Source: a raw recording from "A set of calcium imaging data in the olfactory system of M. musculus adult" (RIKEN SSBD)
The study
In vivo two-photon GCaMP imaging of the adult mouse olfactory system (sensory neurons, their axon terminals in glomeruli, mitral/tufted cells), comparing activity during nasal airflow and during odors at several dilutions.

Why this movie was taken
It is one recording of a series with mixtures of valeraldehyde and amyl acetate under periodic or continuous airflow. Here the label is VALaa 1:100000 (proportions unknown) with periodic airflow, inferred as one artificial sniff per 0.6 s. The tissue is olfactory bulb, inferred to be mitral/tufted cell dendrites in glomeruli; GCaMP (variant not recorded) brightens when calcium rises. Both panels show the same 509 x 24 µm strip, 0.66 µm per pixel, enlarged 3x. Top: fluorescence in gray, fixed contrast, lightly smoothed. Bottom: dF/F against the mean of 41-46 s, blurred by 4 µm: black no change, red +30%, yellow +80%, white +150% or more, blue -25%, cyan -50%. There are 188 frames, 0.106 s apart, each the mean of 3 scans, covering 41.0-60.8 s of a 315 s recording. Odor times are not recorded; the first of six presentations is inferred at about 48 s from sampled trials of the series. No breathing trace; no motion, bleaching or detector-offset correction. The excerpt was not chosen for its content and may be uneventful.

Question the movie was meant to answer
Does the signal in the strip change with the sniff cycle or around the inferred odor time, and if so where, when and in which direction?

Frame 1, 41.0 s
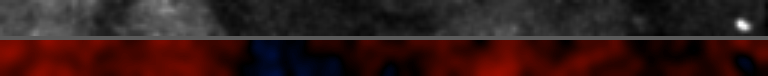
The strip probably crosses several glomeruli of the olfactory bulb, where axons of sensory neurons sharing one odorant receptor release glutamate onto the dendritic tufts of mitral and tufted cells. Those dendrites depolarise and admit calcium, which GCaMP reports, while periglomerular and short-axon cells restrain both the axon terminals and the tufts. Airflow alone can drive this circuit, since mouse sensory neurons also show receptor-dependent mechanical sensitivity (PMC13116878), so each artificial sniff may evoke a small calcium transient before odor arrives. The experiment asks how a dilute valeraldehyde and amyl acetate mixture alters that rhythm: adding to it, suppressing it, or doing either in different glomeruli.

Now, about 7 s before the inferred odor, two adjacent stretches of bright neuropil, probably glomerular tufts, are separated by a darker gap from a dimmer, broader patch. Calcium signal in all three sits modestly above the 41-46 s mean, by roughly 5-15%, while the darker tissue between the pair and the patch is near or slightly below it. This could be the crest of an airflow-driven transient, but one frame cannot separate that from slow drift or slight tissue movement. A compact, very bright body, perhaps a GCaMP-filled soma or autofluorescent debris, shows little change.

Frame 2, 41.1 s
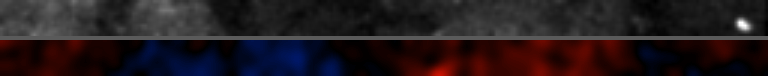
The two bright tufts have lost the excess signal they showed 0.1 s ago: the outer one is now only about 5% above the 41-46 s mean, and its inner neighbour is about 5% below it. The broader, dimmer patch stays about 5-10% above the mean, so the strip is not dimming uniformly.

If this is calcium, it is the tail of an airflow-driven transient ending earlier in one pair of glomeruli than in another. Sniff-locked timing differences are known in mitral and tufted cells, tufted cells and mitral cells preferring different parts of the cycle (PMC7378796). The inner tuft loses about 15% of its signal in 0.1 s, which is quick but not out of reach of a fast GCaMP variant if much of the resting glow reports calcium. Slight axial movement cannot be excluded, but it should affect neighbouring tissue together; the compact body stays in place, which argues against a large sideways shift. Only a repeat every 0.6 s would tie this to the sniff.

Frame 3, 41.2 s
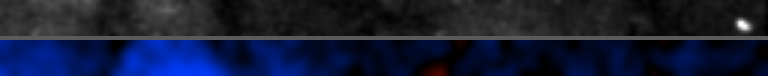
The calcium signal has now fallen along almost the whole strip, as expected if the glomerular tufts are between airflow-driven transients. The inner bright tuft drops furthest, to roughly 20% below the 41-46 s mean. Its outer neighbour reaches about 10% below, and the broad dim patch, still elevated 0.1 s ago, loses its excess and slips to a few percent below, except at one small spot. The patch thus falls about one frame after the bright pair began to, which fits the phase lag suggested earlier.

Values below the mean need not signify inhibition: because the reference averages over many sniffs, the troughs lie below it. Falling glutamate release, calcium extrusion and feedback from periglomerular cells could all contribute, but none is separable here.

The stretch of dim neuropil in the gap is also 5-10% low, so out-of-focus signal or slight axial movement may add a small shared component. It cannot be the whole cause, since the tufts fall by different amounts and at different times.

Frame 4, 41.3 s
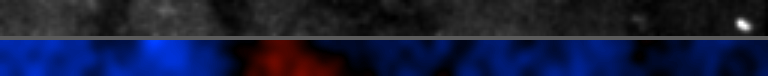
A separate stretch of neuropil within the dim gap, beyond the inner bright tuft, is now probably being excited while its neighbours sit in their trough. Its signal goes from about 8% below the 41-46 s mean to about 8% above, locally more, within 0.1 s. The broad patch keeps falling, to about 10% below, and the outer tuft dips to about 15% below. The inner tuft has stopped falling.

This stretch has fairly sharp borders and spans roughly 55 µm, so it probably holds another, dimmer glomerulus rather than background. Simultaneous rise and fall rules out uniform dimming. The dim tuft may follow the sniff at a different phase, set by receptor input and periglomerular inhibition, or it may be firing a burst of its own that is not paced by the air pulses. GCaMP can rise this quickly. Axial movement bringing other dendrites into focus would be expected to disturb the neighbouring tufts too, so it is a weaker explanation.

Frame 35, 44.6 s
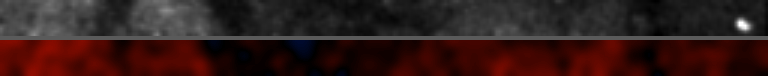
The bright glomerular tufts have cycled every 0.6 s between low and high calcium since the start, rather than settling at a new level, as expected if each air pulse re-excites them before odor. In the latest rise, the inner tuft climbs from about 25% below the 41-46 s mean and the outer from about 20% below, both to 13-14% above within about 0.2 s; at 44.6 s the inner is already easing. The broad patch stays low while the pair starts up, then reaches about 10% above the mean.

The pair leading by about one frame on the rise, as it did on the earlier fall, strengthens the case for a phase lag, perhaps from different receptor-input latencies or periglomerular inhibition. A 0.2 s rise is plausible for GCaMP, and the pair's fine texture brightens in place, so a large focus shift is unlikely, though pulsatile movement remains possible.

The gap neuropil behaves differently. The rise that began at 41.3 s grew to about 18% above the mean by 41.5-41.6 s and was over by 41.8 s, and another brief one reached about 15% near 43.4 s; in the latest cycle it stays near the mean. These are probably irregular bursts in a separate glomerulus rather than a fixed sniff phase.

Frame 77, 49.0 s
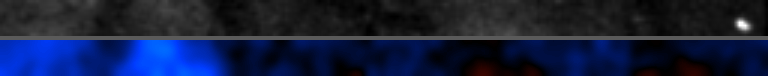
The bright pair of glomerular tufts is losing calcium at the end of another probable airflow-driven transient. No odor response is visible yet, although the inferred onset passed about 1 s ago. The 0.6 s cycle has run on without a break since 44.6 s. The latest crest, at 48.6-48.7 s, is weak in the inner tuft, about 10% above the 41-46 s mean after 25-30% at 47.5 and 48.1 s, while the outer reaches about 11%. Over the next 0.3 s the inner tuft falls first, to about 25% below, and its outer neighbour follows to about 20% below. The broad patch stays near or slightly above the mean until 48.8 s, then slips to 2-8% below.

This trough is no deeper than earlier ones, so there is no sign of odor-recruited inhibition. The weak crest could be ordinary sniff-to-sniff variation. Fine texture dims in place over several frames, which fits calcium clearance.

The gap neuropil fired again in this interval. It stayed about 5-12% above the mean from 47.5 to 47.8 s, through a crest of the pair and into their next trough, when its neighbours were 15-20% low. Activity that spans two phases of the sniff supports a separate glomerulus that the air pulses pace only weakly.

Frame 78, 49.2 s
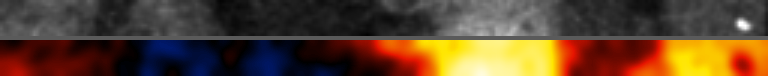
Odor has probably now reached the epithelium: within one 0.1 s frame, mitral/tufted dendrites in the broad patch take up far more calcium than airflow alone evoked. GCaMP signal there rises from near the 41-46 s mean to roughly 100-140% above it, against earlier crests of about 10%. Neuropil around the compact body rises to about 70-80%, while the stretch between reaches only 10-20%. The responding part of the patch has sharp edges and spans roughly 90-100 µm, a little wider than the median mouse glomerulus of about 78 µm (PMC12686850), so these are probably two glomeruli whose receptors detect the mixture, their axons releasing a strong, synchronous burst of glutamate.

The bright pair is on an ordinary upstroke, the outer tuft to about 10% above the mean and the inner to about 5-10% below, so the odor arrives with an air pulse. On earlier sniffs the patch trailed this upstroke by about 0.08 s; now it rises with the pair. Strong receptor drive has probably shortened its latency. Such large, sharply bounded brightening, with the compact body in place, makes movement an unlikely cause.

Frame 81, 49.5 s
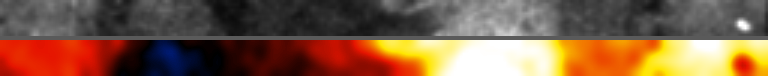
Mitral/tufted dendrites in the two odor-responsive glomeruli reach the crest of their first odor-evoked transient and begin to turn over. The broad patch is at least 150% above the 41-46 s mean at 49.3-49.4 s, the display ceiling, so its true height is hidden, and parts have eased back by 49.5 s. Neuropil around the compact body follows nearly the same course: about 125% at 49.3 s, 135% at 49.4 s and 124% at 49.5 s. The two therefore probably receive nearly synchronous input from the same odor-laden sniff.

The bright pair now diverges. The outer tuft reaches about 40% by 49.4 s and is still near 30% at 49.5 s, well beyond its earlier crests of 10-15%, so it probably receives weaker odor input on top of airflow. The inner tuft reaches only about 10%, then drops slightly below the mean. That crest is smaller than most before odor, when they averaged about 20%, but the sniff just before odor was equally weak, so lateral inhibition is possible rather than shown.

The stretch between the two responders rises to 45-60%, which may include scattered light from them.

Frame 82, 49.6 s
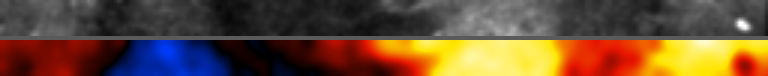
The input from the first odor-laden sniff is probably waning: as receptor axons release less glutamate, dendrites in both responding glomeruli start clearing calcium. The broad patch falls from the display ceiling to about 105-110% above the 41-46 s mean. Neuropil around the compact body drops to about 95%, in step with it. Both remain far above their airflow-only crests, as expected if GCaMP and residual calcium outlast the input.

The inner tuft falls to roughly 15% below the mean, from about 3% below at 49.5 s, and has not yet bottomed. The fall belongs to its usual airflow cycle and gives no clear sign of added lateral inhibition. The outer tuft, about 20% below the mean in the trough at 49.0 s, now stays about 15% above it, strengthening the case for weak odor input. The stretch between the responders also drops, to about 30%. The whole strip dims together because all its tufts share the sniff cycle, though slight axial movement could add to the fall.

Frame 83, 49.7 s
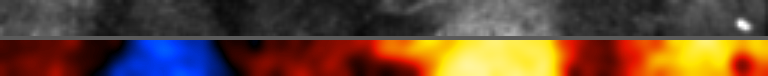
Dendrites in the two odor-responsive glomeruli hold much of their calcium at the low point after the first odor-laden sniff, while weaker transients around them run down. The broad patch levels off near 105% above the 41-46 s mean, and neuropil around the compact body slips to about 80%. The stretch between them falls much further, to about 17% from about 31% one frame earlier and nearly 60% at its crest. Scattered light should follow the responders, so it cannot explain most of that signal; dendrites there probably had a brief, weaker transient of their own.

The inner tuft reaches its airflow trough, about 22-25% below the mean. This comes about 0.6 s after the trough at 49.0 s and is no deeper, so its airflow rhythm continues through the odor. The outer tuft eases to about 10% above, still lifted relative to its usual trough. The gap neuropil rises from about 5% to 15% above the mean while the inner tuft is low, which again suggests separate activity, although light or input spreading from the responding patch could contribute here.

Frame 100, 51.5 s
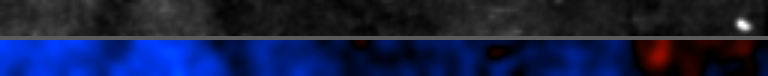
The odor response came as a train locked to the sniff rather than one long rise, and its calcium is now almost cleared. A second odor-laden sniff drove both responding glomeruli back up at 49.8-49.9 s, the broad patch again to at least 150% above the 41-46 s mean and neuropil around the compact body to about 130%, nearly matching the first burst. The patch again rose no later than the bright pair. The outer tuft (about 36%) and the stretch between the responders (about 47%) responded again too. A third, weaker crest followed at 50.5 s, about 55% and 47% in the two responders, so the odor was probably leaving.

At 51.5 s the patch is about 5% below the mean, within its pre-odor trough range. Neuropil around the compact body is near the mean after a crest of about 26% at 51.2 s, a longer tail that could reflect slower clearance or lingering input.

The outer tuft's odor-period excess has also gone; it is about 20% below the mean. The inner tuft made only a small second crest during odor (13%), then crests of 25-29% at 50.4 and 51.1 s, within its pre-odor range of about 10-30%, before its present trough about 22% below. Lasting lateral inhibition is therefore unlikely, and rebound is not established.

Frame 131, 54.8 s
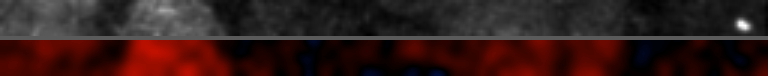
The bulb has returned to its airflow-driven rhythm: the odor-evoked calcium is gone, while the sniff-coupled tufts keep cycling. Neuropil around the compact body kept small, shrinking crests after the odor, about 16% above the 41-46 s mean at 51.8 s, about 10% until 53.6 s and only about 2% now. Lingering input or slow calcium clearance there has therefore faded over about 3 s, leaving a weak airflow cycle. The broad patch swings only from about 7% below to 10% above, as before odor.

The inner tuft climbs from about 25% below at 54.4 s to about 19% above, again ahead of the patch by about a frame. Crests in this interval range from about 7 to 26%, much as before odor, so no lasting suppression or enhancement is evident. The troughs at 51.5 and 54.4 s are five 0.6 s sniffs apart, as pacing by the air pulses would predict.

The gap neuropil does not simply follow. It sits 5-15% low from 53.1 to 54.6 s through two crests of the pair, then returns to the mean. This sustained low spell fits a glomerulus with its own irregular activity better than a late sniff phase.

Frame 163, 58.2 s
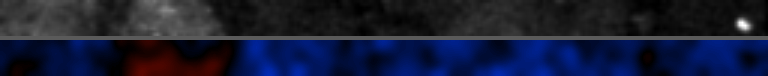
The tufts are still being paced by airflow about 9 s after the odor response began, with no sign of renewed odor drive. The inner tuft empties faster and further, to about 25% below the 41-46 s mean at 58.0 s; the outer tuft bottoms with it at about 22% below. These troughs match those at 49.0 and 51.5 s, and come six 0.6 s sniffs after the one at 54.4 s. Crests between them have varied from about 10 to 28%, so the strength of each airflow response still changes from sniff to sniff. The inner tuft then climbs within about 0.1 s to about 5% above the mean, while the outer tuft is still about 5% below and the broad patch about 9% below. That order again supports earlier airflow excitation of the pair.

Neuropil around the compact body also slips from near the mean to roughly 10% below. Gap neuropil is similarly low, so this shared component could be weak, widespread drive, out-of-focus neuropil or slight axial movement.

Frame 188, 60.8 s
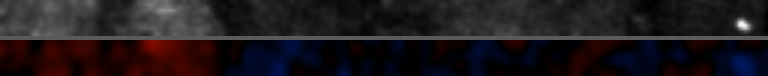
Airflow still drives the tufts as the excerpt ends, about 11.5 s after the odor response began, and no second odor response has appeared. At 60.4-60.5 s the inner tuft is about 20% below the 41-46 s mean and its outer neighbour about 18% below, four 0.6 s sniffs after the trough at 58.0 s. Both refill within 0.2 s, to about 14% and 9% above, then begin to ease. The inner tuft's last crests of about 30, 25 and 14% span most of its pre-odor range, so differences in crest height probably reflect sniff-to-sniff variation.

The broad patch is about 14% low in the trough and only regains the mean as the pair crests; it had reached about 6% on the previous sniff, and the whole strip has dimmed by a few percent over the recording. Neuropil around the compact body follows similarly. The gap neuropil fired briefly again, about 12% above the mean at 58.9 s and 11% at 60.4 s, the latter while the pair was in its trough. This irregular timing, seen repeatedly, makes separate activity in a dim glomerulus more likely than noise.

Overall, the probable odor response was a strong train of about three sniffs in two glomeruli, with weaker responses in the outer tuft and in the stretch between the responders, leaving the airflow rhythm largely unchanged.

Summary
Sensory-neuron axons excite mitral and tufted dendrites within glomeruli, where local interneurons limit and time their activity. Here GCaMP reports three kinds of activity.

From 41.0 to 60.8 s, calcium signal in a bright pair of tufts rises and falls every 0.60 s with the air pulses. The inner tuft swings most, from roughly 20-25% below to 10-30% above the 41-46 s mean. A broader patch follows about 0.08 s later with swings of about 10% each way.

Between 49.0 and 49.2 s, probably with the first odor-laden sniff, the broad patch and the neuropil around the compact body gain far more calcium. They reach at least 150% and about 135% above the mean at 49.4 s, dip at 49.7 s, and climb again to similar heights at 49.9 s. A third crest at 50.5 s is about a third as large, and both are near the mean by 51.5 s, with a small tail around the compact body until about 53.6 s. The outer tuft (to about 40%) and the stretch between the responders respond more weakly; the inner tuft keeps cycling. No second odor-like response follows.

A dim tuft in the gap between the pair and the patch shows brief, irregular rises (41.5, 43.4, 47.5-47.8, 58.9, 60.4 s) only weakly tied to the sniff.

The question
Yes, for both. The sniff-cycle change is strongest in the bright pair, weaker and later in the patch. The same cycle appears in the other periodic-airflow recording of the series and is absent in two recordings of the same tissue under continuous airflow, so the air pulses, not the animal's own breathing, drive it. In rats too, continuous nasal airflow evokes no respiration-related slow bulbar rhythm (PMC3027679). Pulses could also move tissue, but texture stays in place and neighbouring tufts differ in timing, so small axial movement is at most a minor part.

Around the inferred odor time two bounded regions brighten, locked to successive sniffs, about 1 s later than the inferred 48 s. The same regions respond in all three other recordings, which use related mixtures. No clear odor suppression appears outside a possible small reduction in the inner tuft. Odor arrival itself is not recorded, and no blank was available.

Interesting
1. The strongest airflow cycling and strongest odor response occur in different tufts (54.8 and 49.5 s). Receptor types may differ in mechanical and odor sensitivity. I am confident of the pattern, which repeats across recordings, less of its cause. Blank-air trials at several flow rates, with receptor axons imaged too, would test it.

2. Odor advances the patch within the sniff. It normally trails the inner tuft by about 0.08 s, but on the first two odor sniffs it rises with it or slightly ahead (49.2 and 49.8 s), and the other periodic recording shows the same. Stronger receptor drive may shorten its latency. Confidence is moderate, since this is about one frame and four sniffs. Faster scans aligned to recorded airflow, over several concentrations, would test it.

3. The inner tuft's crests are only 10 and 13% during odor, against an average of about 21% before, and 25-29% at 50.4 and 51.1 s. This could mean brief lateral inhibition and rebound. Confidence is low: the crest just before odor was equally small, pre-odor crests reached 31%, and the other periodic recording has a small first odor crest but no rebound. Averaging all six presentations against blanks, with local GABA receptors blocked, would test it.

4. The gap tuft's irregular bursts occur in all four recordings, with periodic and with continuous airflow, so they are probably spontaneous or centrally driven activity of one glomerulus. Confidence is moderate. Imaging its receptor axons, or plugging the nostril, would show whether the bursts come from the nose.

